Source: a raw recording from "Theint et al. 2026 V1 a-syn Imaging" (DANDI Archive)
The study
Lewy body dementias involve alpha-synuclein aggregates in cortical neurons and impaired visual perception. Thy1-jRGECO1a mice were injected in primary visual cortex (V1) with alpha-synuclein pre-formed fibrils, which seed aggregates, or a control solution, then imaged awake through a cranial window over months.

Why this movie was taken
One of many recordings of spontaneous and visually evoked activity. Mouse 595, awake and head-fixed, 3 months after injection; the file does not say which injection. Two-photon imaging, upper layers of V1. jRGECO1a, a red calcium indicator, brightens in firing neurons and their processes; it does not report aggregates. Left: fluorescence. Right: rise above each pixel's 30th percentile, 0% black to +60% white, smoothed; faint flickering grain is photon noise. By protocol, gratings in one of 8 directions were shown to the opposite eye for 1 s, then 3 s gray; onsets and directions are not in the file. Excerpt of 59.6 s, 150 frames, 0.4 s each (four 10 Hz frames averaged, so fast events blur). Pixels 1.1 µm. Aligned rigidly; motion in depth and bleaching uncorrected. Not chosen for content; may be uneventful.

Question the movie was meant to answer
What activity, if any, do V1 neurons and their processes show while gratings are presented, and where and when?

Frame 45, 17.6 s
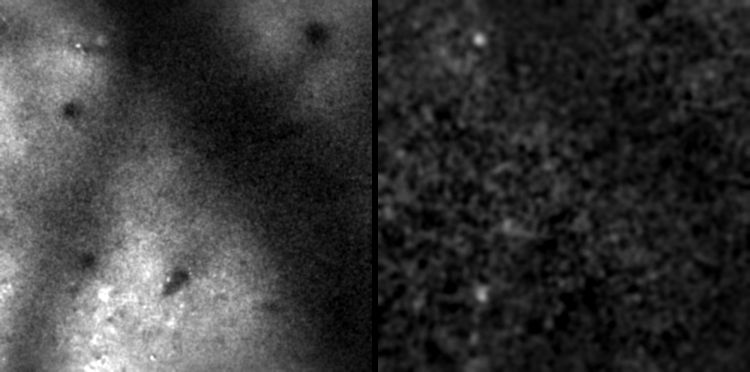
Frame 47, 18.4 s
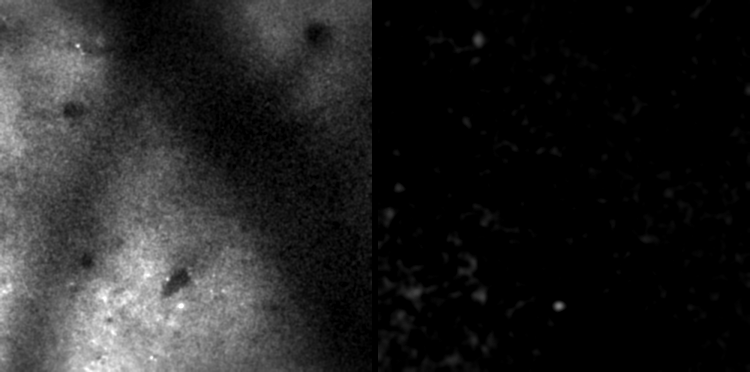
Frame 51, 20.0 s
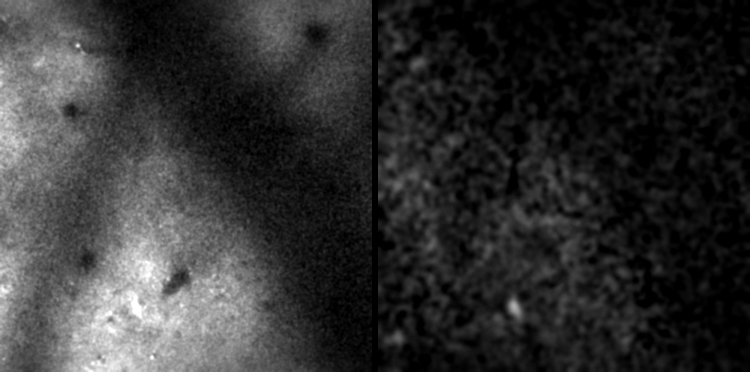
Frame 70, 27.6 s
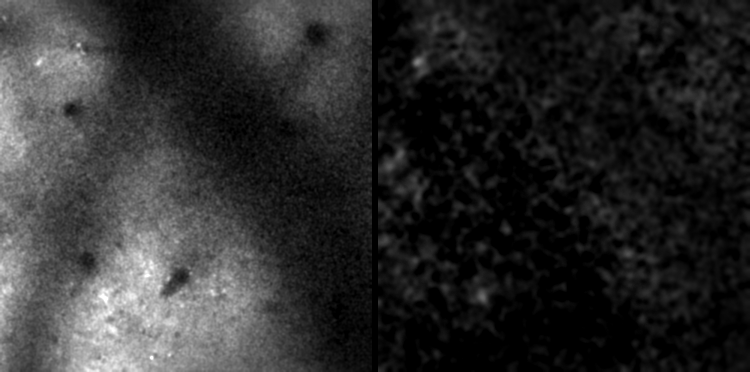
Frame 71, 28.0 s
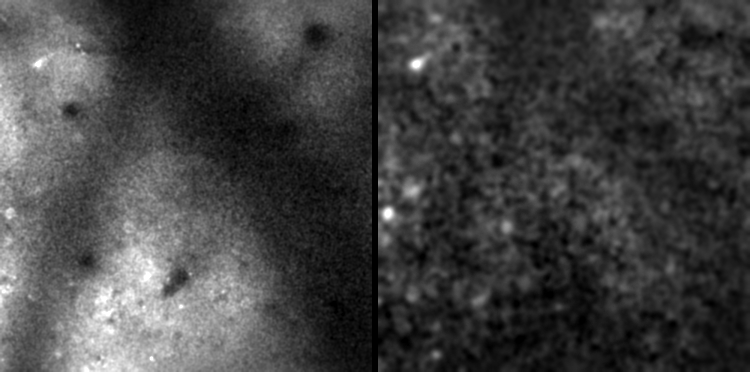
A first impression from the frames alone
One site probably fired on about four consecutive 4.0 s cycles (about 12, 16, 20 and 23.6 s) and again at 47.6 s, near one phase of the cycle. Seen: a compact spot at one position is visible at 11.6, 16.8, 20.0-20.4, 23.6 and 47.6 s, with a faint hint at 3.2 s. The notes recorded a cell near this corner only at 12.0 and 16.0 s. The times lie within about 0.8 s of whole multiples of 4.0 s. The spot is not evident at other frames of similar phase (8.4, 28.0, 40.0, 44.0 s), so it responds in a run of cycles and not always. Inference: this may be a weakly tuned cell or dendrite driven by nearly every grating and then adapting or losing gain. Most other cells fired sparsely, as tuned neurons would. If real, it is the best single-site evidence for stimulus pacing and could fix the phase of the cycle. The spots are weak, and the frames shown sample time unevenly.

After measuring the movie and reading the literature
One likely neuron fires on the stimulus clock
One small spot, probably a neuron, in a mouse's visual cortex brightened in 6 of 15 picture cycles, each time at nearly the same point of the 4-second cycle, but about two seconds away from when most clock-locked spots in these movies responded; chance is not ruled out.

The tests that would settle this could not be run: the stimulus onsets and directions, the 10 Hz frames and the other cycles of the recording are not available, and the source paper could not be read.

The spot is real. In the ring-subtracted trace of all 150 frames, one place near the corner of the field has five clear transients, at 12.0, 16.0, 20.0-20.4, 23.6 and 47.6 s, and one weak one at 3.6 s, in 6 of 15 cycles; no off-phase peak was found down to z 2. The first reader's times hold. The averaged spot is about 12 µm wide, its centroid stays within about 3 px, and it does not follow the field-wide signal (r = 0.11). Rigid motion and neuropil are poor explanations; movement in depth is not excluded. Averaging four frames blurs timing but cannot create a 4 s rhythm.

The timing is tight (vector strength 0.89-0.95, best period 3.98 s). Within this movie a search over sites gives 0.006. Over 133 testable sites in five grating movies, an equally tight off-phase site appears by chance with probability 0.09. The whole-trace 4 s amplitude is unremarkable, because the site is usually silent.

Pacing itself is expected of V1. Tightly locked sites number 19 of 133 in the five grating movies against about 1.2 by chance, in 4 of the 5 movies, and 0 of 42 in the single black-screen movie.

The first reader's mechanism fits less well. Without onset times, a clock can still be read from the dark vessel shadow, which brightens at 1.2-2.0 s of each cycle with a stable phase. It may be out-of-focus neuropil or monitor light; either would follow the stimulus. Of the 19 locked sites, 15 trail this signal by 0.49-0.91 s, including the other locked site here. The reported site is one of four that do not: it fires about 2 s from that group. The other three, in mouse 408, have four events each. Against the weaker, non-significant bright-tissue phase, the lag is smaller, -0.9 s. So a plain onset response to nearly every grating is unlikely, and this site alone should not be used to fix the cycle's phase. A late or offset-related response on some trials is possible but untested. The falling peaks suggest adaptation, yet a full-size event returns at 47.6 s, and the field-wide response was no larger in its active cycles.

Nearest opened work, PMC6181368, reports brief tuned grating responses in this mouse line. What remains new is one unproven off-phase site.

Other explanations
1. Chance alignment of unpaced firing: about 0.3. For: six events, post hoc choice; P = 0.09 for an equally tight off-phase site anywhere in the 133 testable sites of five grating movies; about 1.05 off-phase locked sites expected, 4 seen (P = 0.02). Against: 0.006 within this movie (0.005 when required off-phase), 0 of 42 locked in black.
2. Ordinary weakly tuned onset response with adaptation or gain loss (first reader): about 0.1. For: four successive events falling 27, 22, 16, 16%. Against: about 2 s from the group of 15 of 19 locked sites; full-size return at 47.6 s; no events at the cycles from 28 to 44 s. Preceding field-wide response was no larger in its active cycles (4.5 against 6.2, median 3.9, raw units), so no sign of shared gain. Direction order unknown.
3. Motion, edge or neuropil bleed-through: about 0.03. Against: fixed centroid, ring-subtracted, r = 0.11 with global signal. Motion in depth is uncorrected and not excluded.
4. Monitor light leak: under 0.02 for this compact spot. It could produce the field-wide clock signal (shadow modulation 4% against 1.3% in tissue), which still would be stimulus-clocked.

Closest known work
Nearest opened: PMC6181368 (passages read), Thy1-jRGECO1a mice, V1, 8-direction gratings, single-cell tuned responses, 52% of cells responsive, half-decay 110-180 ms. Same: line, area, stimulus kind, brief locked transients. Differs: anesthetized, known onsets, trial averages. Left as new: only that one site fires about 2 s from the common phase, unproven.
PMC7092962 (passages read): about half of superficial layer 2/3 cells respond to gratings; same sparse responsiveness, no phase-of-cycle result in the passages read.
PMC9981605 (passages read): adaptation and expectation alter grating gain; 4 Hz stream without gaps, so not this cycle.
PMC8397750 (abstract only): episodic V1 responses with gain unstable across weeks; different stimulus and timescale.
PMC11039481 (abstract only): delayed V1 responses to illusory gratings; different stimulus.

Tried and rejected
Neuropil, edge and in-plane motion. Adjacent spot (29, 351) as the same source: co-active only at 12.0 s, otherwise firing at 22.4, 24.4, 40.4, 43.2 and 56.8 s. Measurements that did not help the reading: the population-mean z trace of the main movie has no 4 s peak (top period 9.4 s), and pooled event phases show no single common peak; bright-tissue 4 s signal not significant (p = 0.17); a 2 s component in bright tissue (p = 0.001) with a bump near phase 0 might suggest a shared second response at the site's phase, but most strong phase-0 events of other sites fell at 28 and 40.4 s, when the site was silent. Processing: four-frame averaging blurs timing to 0.4 s and cannot create a 4 s rhythm; the 30th-percentile display was bypassed by using the fluorescence panel; the excerpt holds 15 of about 37 cycles and could make a brief run look typical.

